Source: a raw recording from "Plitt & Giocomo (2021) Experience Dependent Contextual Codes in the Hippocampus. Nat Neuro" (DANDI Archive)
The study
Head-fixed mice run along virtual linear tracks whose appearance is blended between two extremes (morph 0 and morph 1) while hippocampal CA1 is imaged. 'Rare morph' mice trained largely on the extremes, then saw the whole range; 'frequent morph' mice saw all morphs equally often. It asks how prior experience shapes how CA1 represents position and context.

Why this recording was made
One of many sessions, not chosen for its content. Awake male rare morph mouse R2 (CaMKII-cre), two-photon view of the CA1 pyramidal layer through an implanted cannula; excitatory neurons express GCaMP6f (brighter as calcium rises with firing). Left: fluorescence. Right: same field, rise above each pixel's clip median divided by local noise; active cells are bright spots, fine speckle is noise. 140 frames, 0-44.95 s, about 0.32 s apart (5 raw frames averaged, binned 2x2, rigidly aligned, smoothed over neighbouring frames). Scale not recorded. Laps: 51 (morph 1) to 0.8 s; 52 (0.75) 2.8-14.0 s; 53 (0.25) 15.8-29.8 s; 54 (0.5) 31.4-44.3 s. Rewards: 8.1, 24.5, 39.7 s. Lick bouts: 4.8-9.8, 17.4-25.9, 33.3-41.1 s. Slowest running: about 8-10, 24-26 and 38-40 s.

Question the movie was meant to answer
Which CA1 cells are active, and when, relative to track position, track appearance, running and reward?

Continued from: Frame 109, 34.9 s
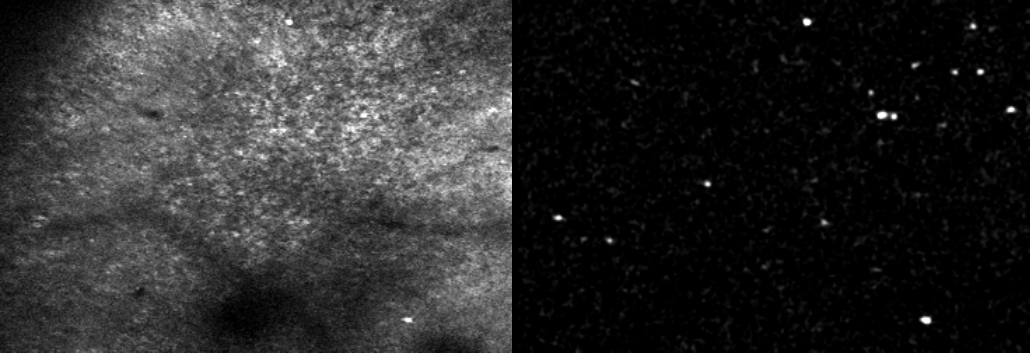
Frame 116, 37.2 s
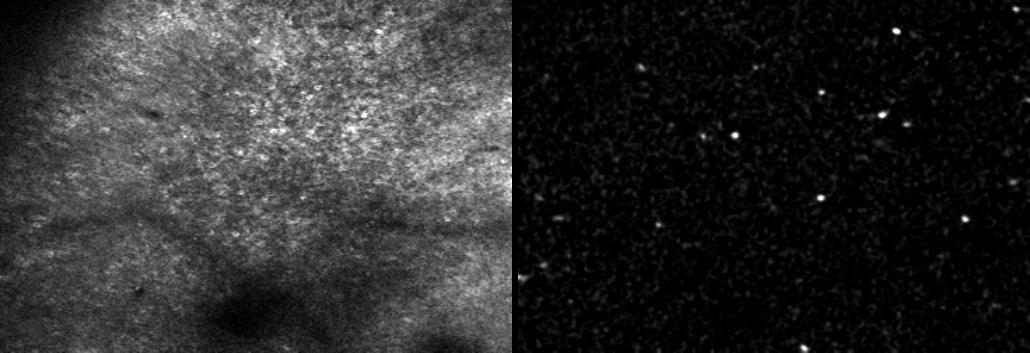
CA1 breaks up the large early-lap set of lap 54 (morph 0.5) in steps and passes activity to a smaller, changing set as reward approaches. Two upper-right cells are nearly lost by 35.2 s, and the top-margin cell by 36.2 s. The lower-right cell, still clear in raw fluorescence at 35.6 s, becomes faint by 36.5 s. The touching pair separates in time: one member fades by 36.2 s, while the other remains bright to 37.2 s, though shrinking. More than two seconds is too long for a single burst's GCaMP6f decay, so this cell probably keeps firing across a longer place field.

By 36.2 s several right-field cells have replaced the earlier ones. One strengthens by 36.5 s and dims by 37.2 s, as two mid-field cells and an upper-right cell emerge. Licking continues throughout, so it cannot set this order.

Part of lap 52's pre-reward group is active again. Six of its 22 strong cells, including the brightest, have fired at 34.6-36.6 s, about three times the chance number. They do so over the same 200-265 cm, while reward still lies about 100 cm ahead. For these cells track position, not distance to reward, sets the firing. The mouse also runs straight through the place where it stopped on lap 52, and the network stays busy there.

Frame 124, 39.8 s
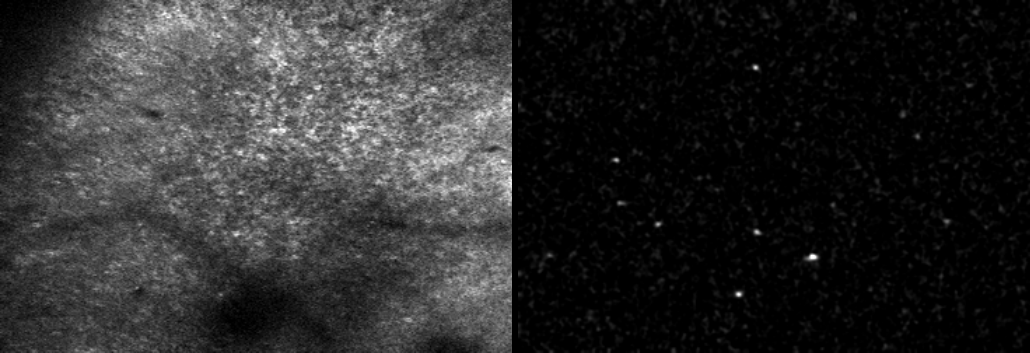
CA1 sheds most of its active set as the mouse slows on lap 54 (morph 0.5), leaving a few cells to cover the final approach to reward. The mid-field and upper-right cells are still strong at 37.5 s, but at 38.2 s only traces remain, although licking continues. Two left-field cells, both rising by 37.5 s, now dominate. One is lost by 39.5 s; the other is still faintly visible at 39.8 s, probably because slow running keeps the mouse in its place field longer.

A mid-field cell starts at 38.5 s, peaks around 38.8 s and then weakens. Two lower cells, faint at 39.5 s, are clear by 39.8 s, one becoming the brightest. Their rise straddles reward at 39.7 s, so goal position and reward response cannot be separated.

The network thins over a second before reward, so reward itself is not needed for quieting; low movement drive fits better, though position still changes with speed. Of the 22 cells that preceded reward on lap 52, only one is active over the same distance before reward here, whereas several fired earlier, at their old track positions. Most of that group was therefore not signalling the approach to reward as such.

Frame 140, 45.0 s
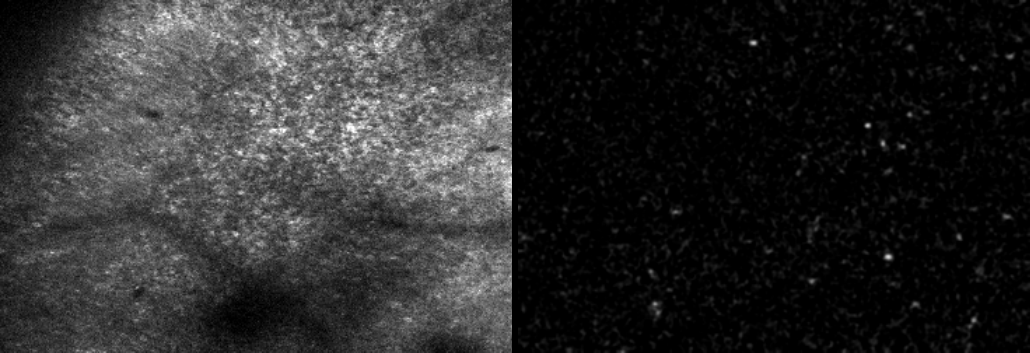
CA1 reaches near-silence just after reward, then rebuilds a broad late-track population on the midpoint blend (0.5), the third blend to show this order. The two lower cells seen at reward are gone by 40.7 s while licking continues, so consumption does not sustain them; a brief goal or reward response remains possible.

A mid-upper cell, faint at 40.7 s, surges by 41.4 s, clear in raw fluorescence. By 42.4 s it dims as a close neighbour appears, and that neighbour is intense by 43.3 s and lost by 44.0 s. More than a dozen cells are active by 43.3 s; renewed running probably restores drive and speeds passage through successive fields. An upper cell outlasts most of them, dominating at 44.0 s.

Many are lap 52's late-track cells, including that upper cell and the top-margin cell, so the quiet-then-broad pattern is built from partly the same cells on 0.75 and 0.5. Lap 53's late cells stay almost silent. The closing cells also resemble the ends of laps 51 and 52.

By 45.0 s, in the gap, the upper cell has gone and a sparse, weak set remains, again resembling the first moments after laps 51 and 52 but not 53. One lower-right cell was already active before the lap ended. The intense left-field gap cell is still dark at 0.7 s, but it came on as late as about a second after a lap before, so the clip ends too soon to judge it.

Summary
CA1 represents an experience by letting a few pyramidal cells fire at a time while inhibition probably keeps the rest quiet. GCaMP6f reports each burst as a bright soma that fades over several hundred milliseconds. Small scattered sets replaced one another in overlapping steps, as expected of place-cell sequences.

Lap 52's end-of-track cells (13.3-14.2 s) largely repeated those of lap 51. In each gap an intense left-field cell fired (1.9-2.9, 14.2-16.2 and 30.7-31.7 s). A top-margin cell opened laps 52, 53 and, weakly, 54 (3.2, 16.2 and 31.7 s). Lap 53 (0.25) then used mostly different cells, whereas lap 54 (0.5) brought back many of lap 52's (0.75), early (32.0-33.6 s), midway (34.0-36.5 s) and late (42.4-44.3 s). Around each reward stop the population thinned (9.4-10.0, 25.2-25.9 and 40.4-41.4 s), then broadened.

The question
CA1 cells fire mainly by track position within one of at least two maps. Aligned by position, population activity on laps 52 and 54 correlates at 0.28 (chance below 0.04), about as well as repeated laps of one morph in another mouse. Lap 53 correlates at 0.07 or less with either, apart from the first 50 cm. CA1 thus treated 0.5 and 0.75 alike, and at the track's end like morph 1, but 0.25 as another context. Whether that is the morph 0 map is untested, because morph 0 never appears.

Part of the group before reward on lap 52 (6.5-8.4 s) fired at the same place on lap 54, 100 cm before reward, so reward approach does not explain those cells. Licking alone drives none of the sequence. Fewer cells are active at low speed. Each blend was seen once, so noise between laps remains possible.

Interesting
1. The maps may switch as a whole rather than blend, perhaps because this mouse trained mainly on the extremes. Confidence is high that laps 52 and 54 share a map and moderate that it is the morph 1 map. Many laps at each morph, with morph 0, would show whether the change is abrupt.

2. Gap activity mixes a common signal with memory of the track just left: the left-field cell fires in three gaps, but the first 0.75 s after lap 53 shares nothing with the others. Confidence is moderate. Varying gap length and the preceding morph would test it.

3. Quieting follows slow running more than place or reward. It came at 265, 325 and 350 cm, began before reward on lap 54 (37.5-38.5 s), and left the tissue in focus. Activity also tracked speed in another session of this mouse, which included a slow unrewarded lap, but not in two frequent-morph mice. Confidence is moderate; moving or omitting reward at matched speeds would separate the causes.

